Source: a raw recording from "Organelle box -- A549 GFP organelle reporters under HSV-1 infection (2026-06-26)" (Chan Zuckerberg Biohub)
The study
Live A549 human lung adenocarcinoma cells, each well carrying one GFP-tagged organelle marker, are left uninfected or given mCherry-tagged herpes simplex virus 1 (HSV-1) at MOI 3 and imaged on a spinning-disk confocal.

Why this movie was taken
It is one field of a collection covering six markers; for this marker there are 32 infected fields (wells B3, C3) and 9 uninfected control fields (well A3). It was not chosen for what it shows. This field received virus. Top left: GFP-tagged SLC3A2, a plasma membrane marker, as a maximum projection that may not span the whole cell depth. Top right: label-free phase, one plane. Bottom left: the virus's mCherry, which fills infected cells, one plane. Bottom right: Hoechst (DNA), one plane. There are 7 frames, at 0, 3, 6, 9, 12, 15 and 18 h after virus was added; 0.352 µm per pixel. Cells can move, divide or detach unseen between frames. Fluorescence is shown with gamma 0.7 at fixed contrast, and the brightest parts can saturate. Bleaching, drift and focus are not corrected. Fields of one well may overlap and are not independent replicates.

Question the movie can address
Do the viral signal, the membrane marker, cell shape and the nuclei change over 18 h after virus is added, and if so when and in which cells?

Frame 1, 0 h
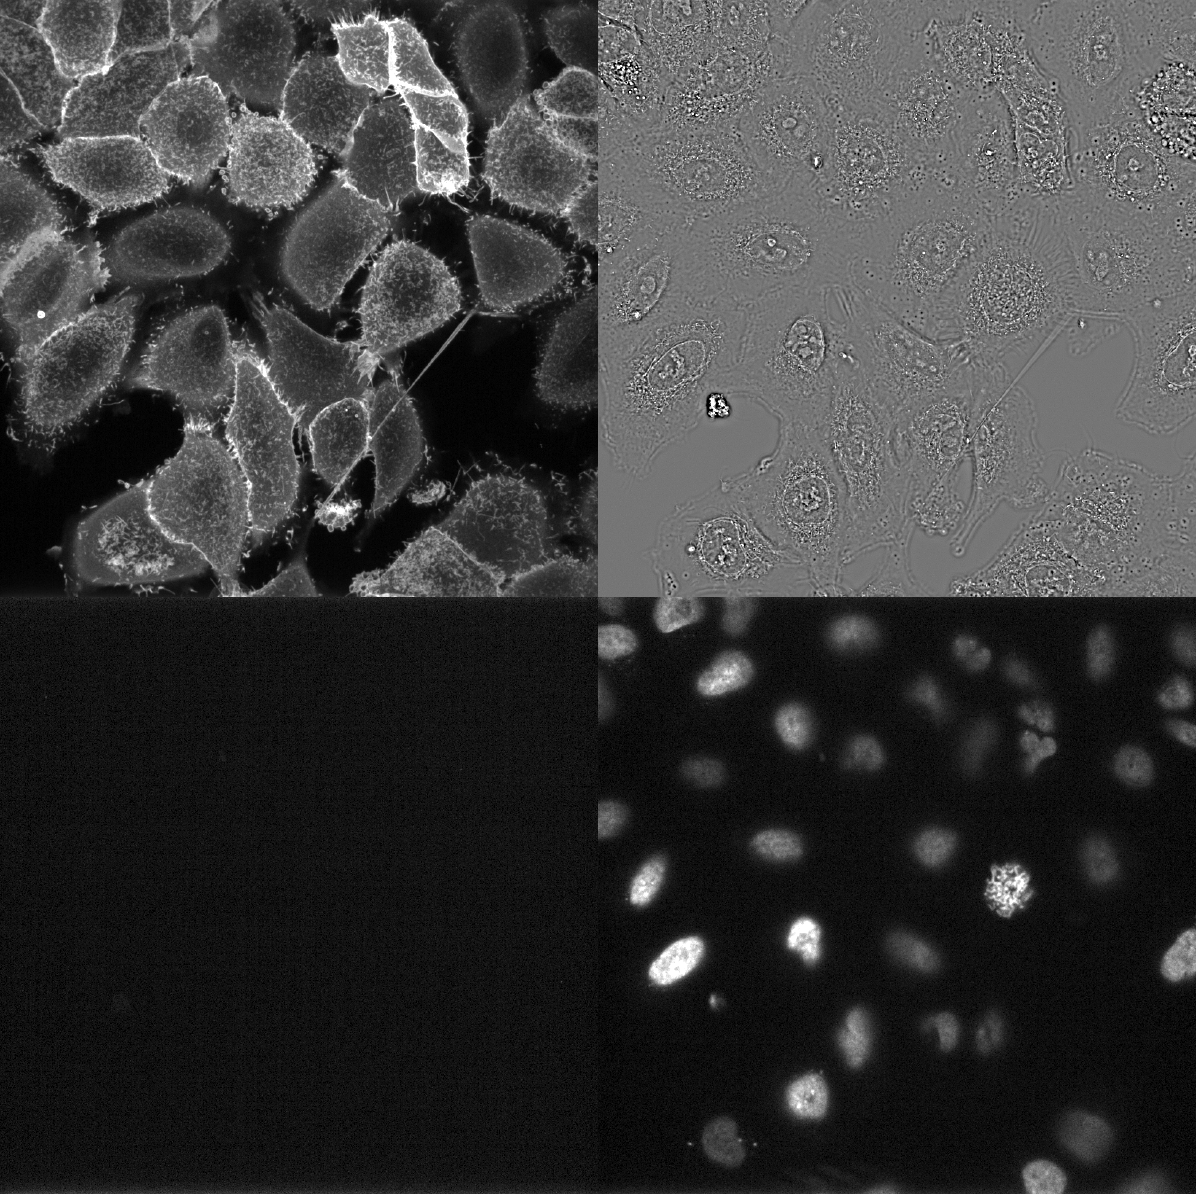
These A549 lung carcinoma cells form a loose, growing epithelial sheet, and each is about to become a potential factory for HSV-1. SLC3A2 (CD98 heavy chain) is a surface glycoprotein that partners amino acid transporters such as LAT1 and binds integrins, so its GFP tag reports plasma membrane shape. Here it outlines cell contacts, dots or short threads on the upper surface that are probably microvilli, fringes of fine protrusions at free edges, and a long, thin membrane strand running across a gap. Its level varies between neighbours; a compact upper cluster is brightest, perhaps from higher expression or stacked membrane.

From other work, HSV-1 fuses with the cell, sends its capsid to a nuclear pore, and transcribes and replicates its DNA in the nucleus, pushing host chromatin aside; infected cells later often round up. mCherry should reveal viral gene expression, while Hoechst reports the nuclei.

At 0 h no cell shows mCherry above background, as expected before viral genes are expressed, so entry cannot be judged. Most cells are flat and spread, with smooth oval interphase nuclei and visible nucleoli; a few nuclei are lobed. One cell has condensed, thread-like chromosomes and no clear nuclear outline in phase, so it is entering mitosis and the population is still cycling.

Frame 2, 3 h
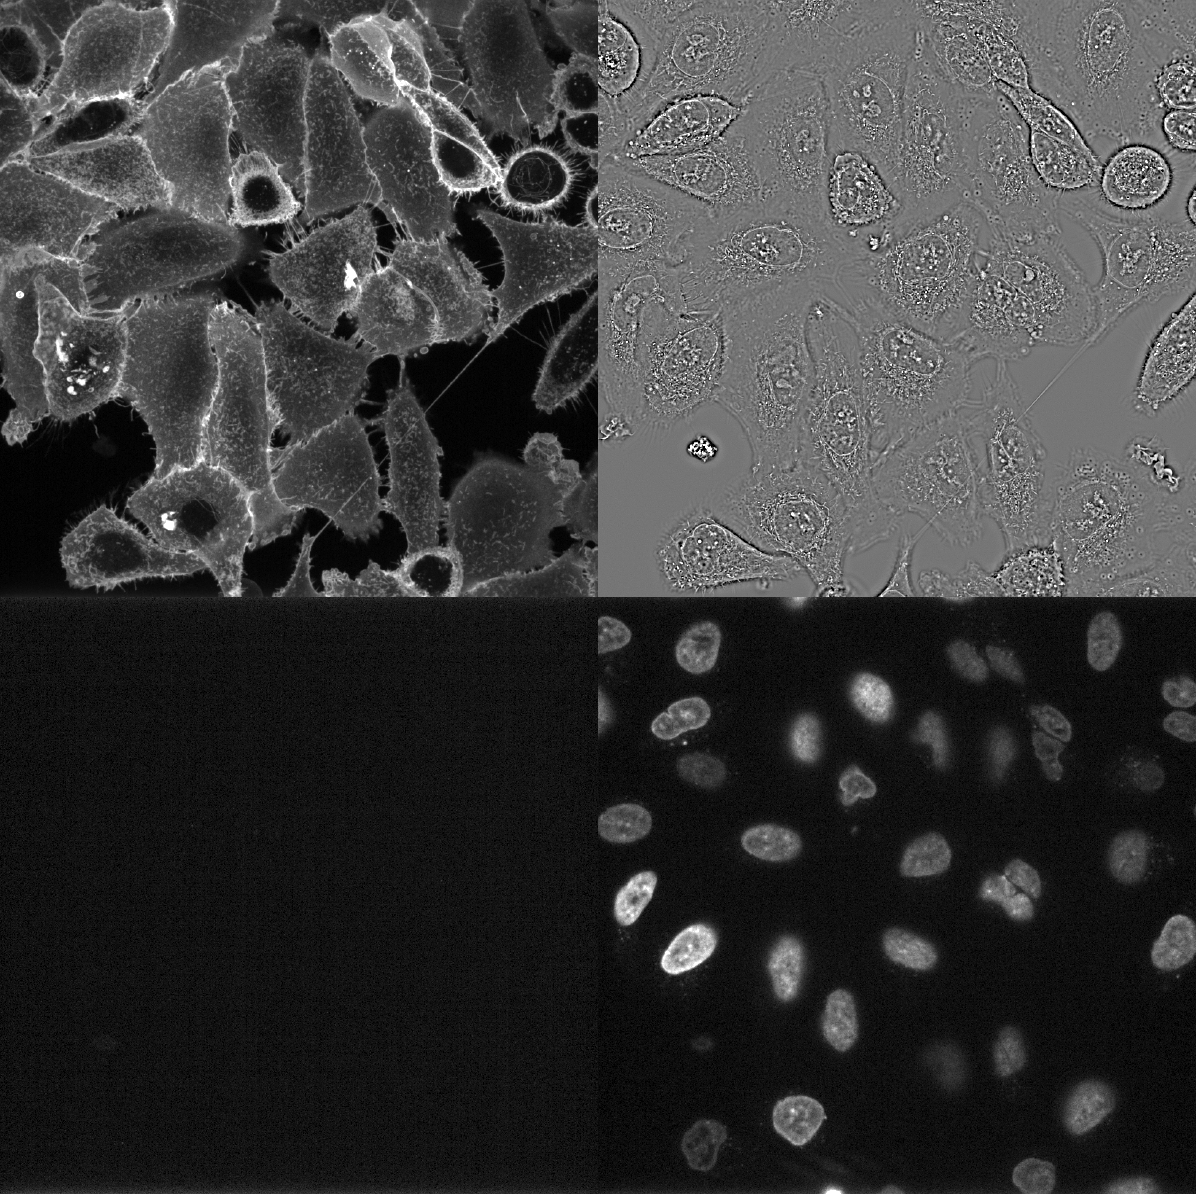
The virus is still silent at the reporter level, with no cell showing mCherry above background, while the sheet remodels unevenly. Many cells stay flat and have spread into broader polygons joined by SLC3A2-lined bridges. A minority pull inward: one near the bright upper cluster is now round with a spiky rim, and a compact neighbour has a small, folded nucleus. The dark centres in SLC3A2 probably mean these taller cells extend past the imaged slices. Uninfected fields show no such wave at 3 h, and their cells keep spreading, so handling stress or routine mitosis is an unlikely cause of most of it. Early infection is the likelier one, though without mCherry it cannot be assigned cell by cell.

The mitotic cell has apparently left mitosis: its condensed chromosomes are replaced by clustered, lobed nuclei, and a curved membrane crosses the site. It probably divided, but the irregular nuclei leave faulty segregation possible.

Three cells now carry very bright SLC3A2 clumps, perhaps internalised membrane or debris stuck on top. The taut strand persists, and most other nuclei remain smooth ovals without obvious chromatin displacement.

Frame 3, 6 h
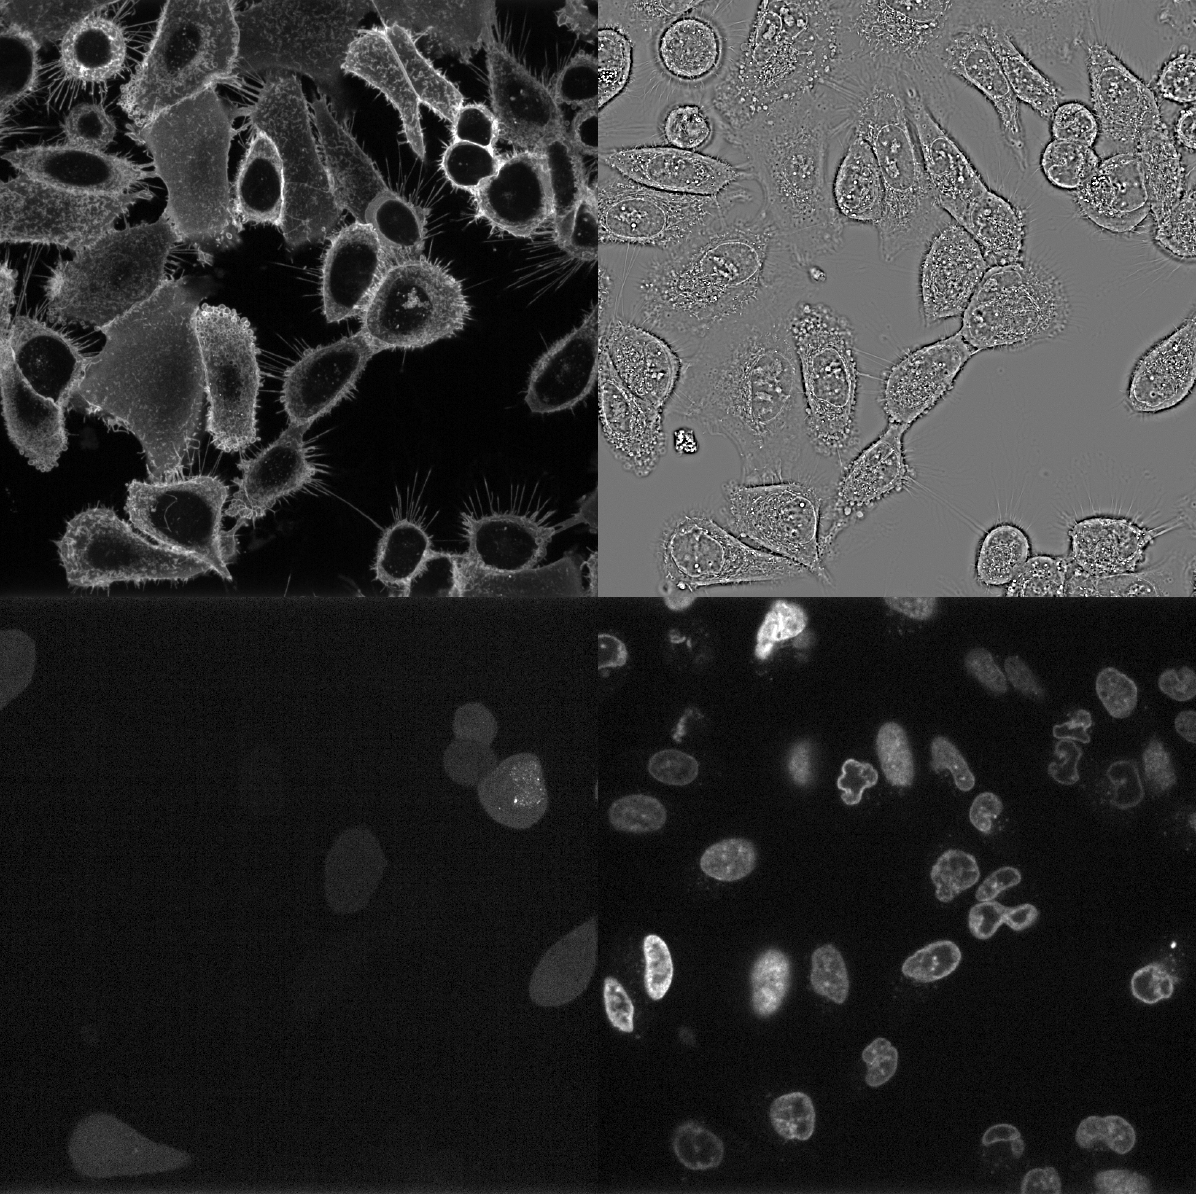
Viral gene expression has now crossed the reporter's threshold: about seven cells show weak mCherry, while most show none. The round, spiky cell seen at 3 h and its compact neighbours appear to be among the positives, so their early contraction was probably infection.

The sheet is coming apart as cells shrink inward and thicken. SLC3A2 now forms narrow rims around dark centres, and the long, straight threads in the new gaps are probably retraction fibres still attached to the substrate. One elongated cell has small blebs. Actin remodelling and loss of adhesion could explain this, but many contracted cells lack visible mCherry and the positive teardrop-shaped cell barely changed, so shape and reporter are not tightly coupled.

Several nuclei, in mCherry-positive and negative cells, are folded or hollow with a Hoechst rim, as expected if replication compartments push chromatin aside. Flat cells mostly keep smooth nuclei. The former mitotic cell apparently encloses several lobed nuclei, favouring failed division.

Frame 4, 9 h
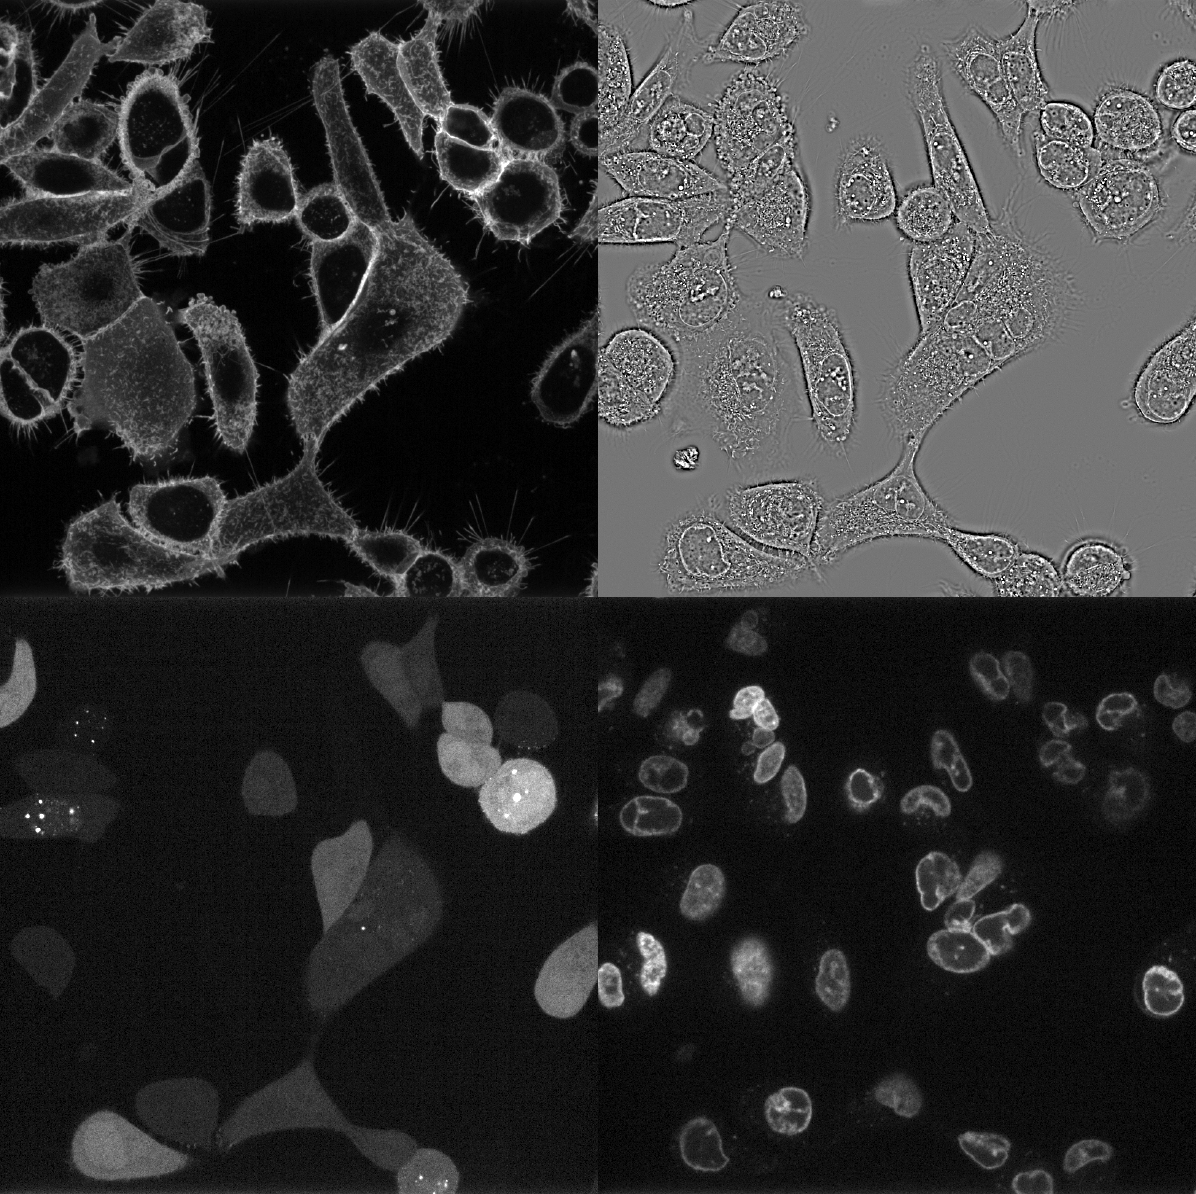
Viral gene expression has spread and intensified: mCherry-positive cells rise from about seven to roughly 18, and the earliest positives are now the brightest. This staggered onset could reflect different viral doses or host-cell states. The rounded cluster leads, and one of its cells also holds bright mCherry puncta of unknown nature. Several large flat cells and the elongated blebbing cell remain negative.

In the centre, the multinucleate cell and its neighbour now appear as one broad cell with about four nuclei, continuous SLC3A2 around the edge and dim mCherry throughout. The border between them is gone, so they probably fused; in other work, HSV-1 glycoproteins can drive this, but overlap or movement during the 3 h gap remains possible. Below it, a narrow contracted cell has re-spread while becoming positive, so infection is not simply rounding cells up.

More nuclei in positive cells show Hoechst confined to a rim or strands, strengthening the case for replication compartments displacing chromatin.

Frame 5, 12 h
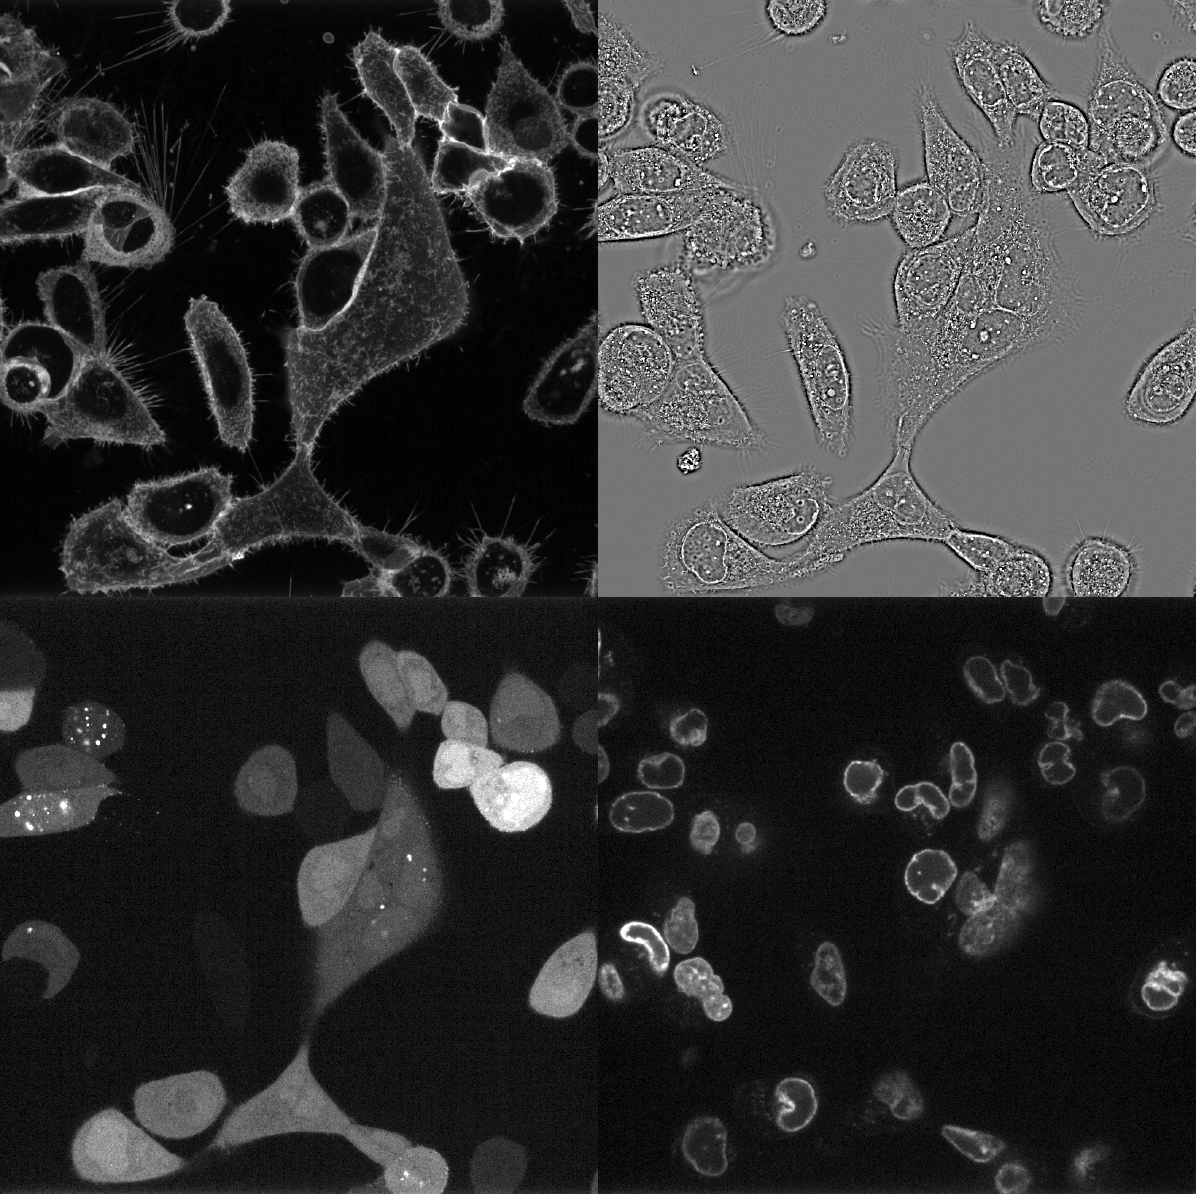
Viral gene expression is now widespread: mCherry has risen in nearly all earlier positives, and roughly 25 cells are above background. The shortening upper elongated cell has only now become clearly positive, and a round cell along the lower edge, faint at 9 h, has roughly doubled, so onset is still staggered. Chromatin displacement deepens too, with several positive cells keeping only a thin Hoechst rim around a nearly empty interior, as expected if replication compartments fill the nucleus. The small round cell above the multinucleate cell also has a rimmed nucleus, although its mCherry has barely risen above background.

The large flat cells on the left have abruptly contracted, leaving long retraction fibres, yet show no clear mCherry. Expression below detection, or responses to infected neighbours, could explain this. A formerly round positive cell has instead drawn out into a teardrop, so shape remains an unreliable infection readout.

At the left edge, a positive cell with a brightly rimmed, crescent-shaped nucleus now curves around an mCherry-negative, SLC3A2-rimmed body. That body holds its own nucleus and lies where a negative cell was pressed against it at 9 h, so it is probably that neighbour, being enclosed cell-in-cell; overlap is possible. The multinucleate cell brightens but keeps a sharp border with its positive neighbour, so infection has not made fusion general.

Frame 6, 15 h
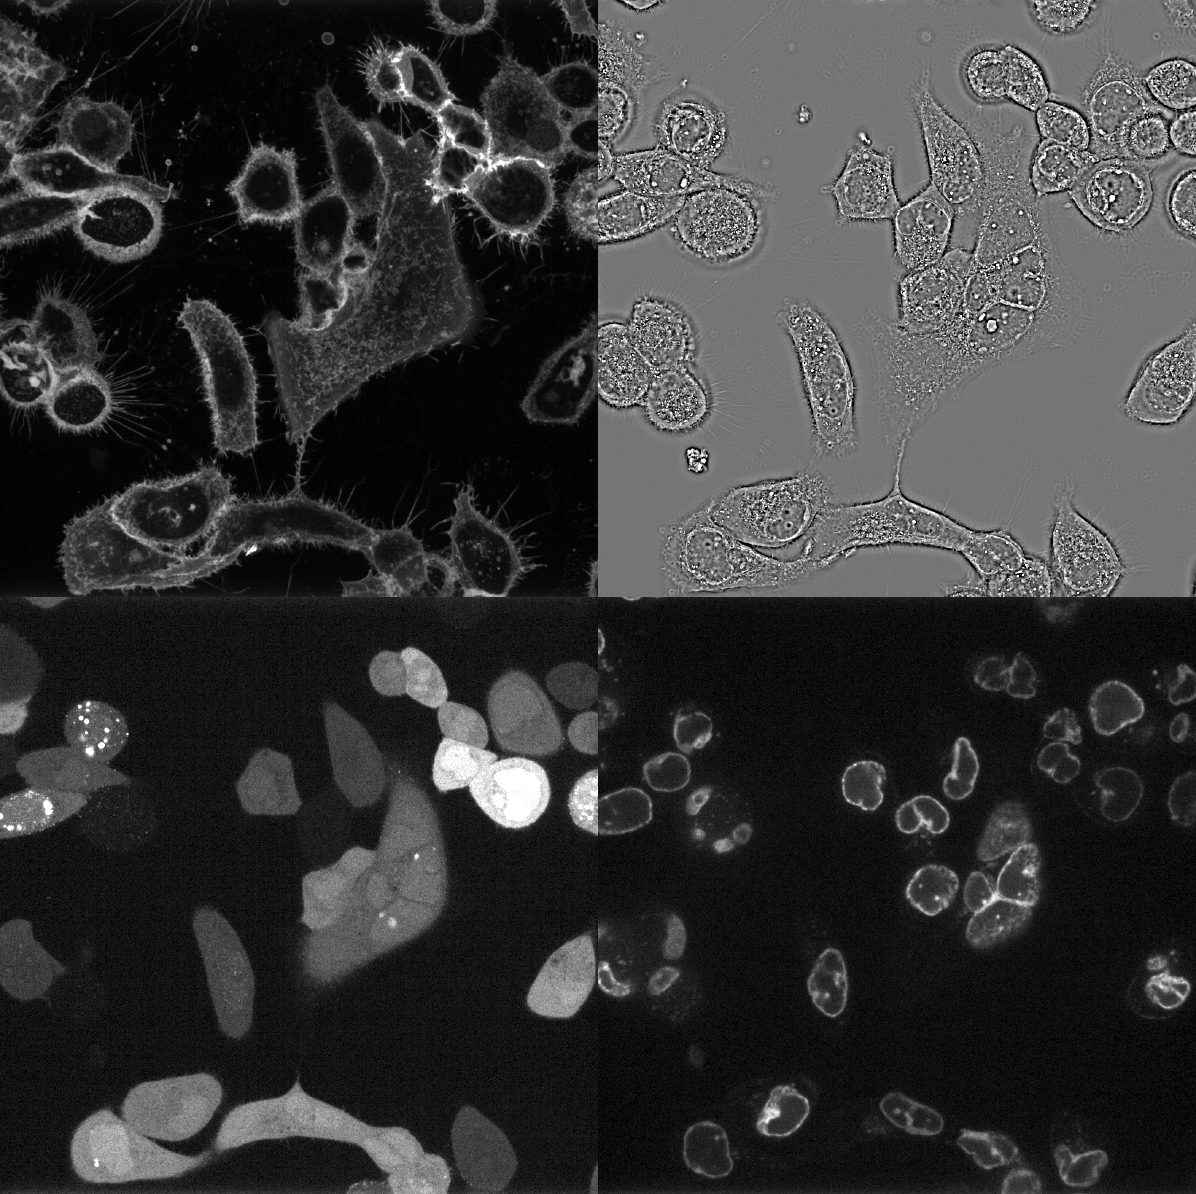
Late infection is now reorganising membranes and nuclei, while onset of viral gene expression is still staggered. The central elongated cell, barely detectable at 12 h, is clearly mCherry-positive, and the brightest cluster climbs further, its round cell strongest over the nucleus.

The smooth border between the multinucleate cell and its left neighbour has broken into SLC3A2-lined folds and small rings. This may be early fusion, but the neighbour's cytoplasm is still about 1.3 to 1.5 times as bright in mCherry, so free cytoplasmic mixing is not shown; membrane folding during contraction would also fit. The multinucleate cell's nuclei are now pressed together with sharper Hoechst rims, consistent with chromatin displacement, though focus may contribute.

On the left, a newly rounded cell holds about four small nuclear bodies around its edge and only faint mCherry. At 12 h a membrane still divided its interior, with a large and a small nucleus; that partition has now largely gone. Two cells may have merged, or one multilobed nucleus may have broken up. The bodies are no brighter than other nuclei and some are hollow, which argues against the condensed chromatin of apoptosis. The apparently enclosed cell is no longer a clean sphere; irregular SLC3A2 clumps occupy its place, so it may have collapsed or moved. Conversely, the positive round cell at the lower edge has re-spread.

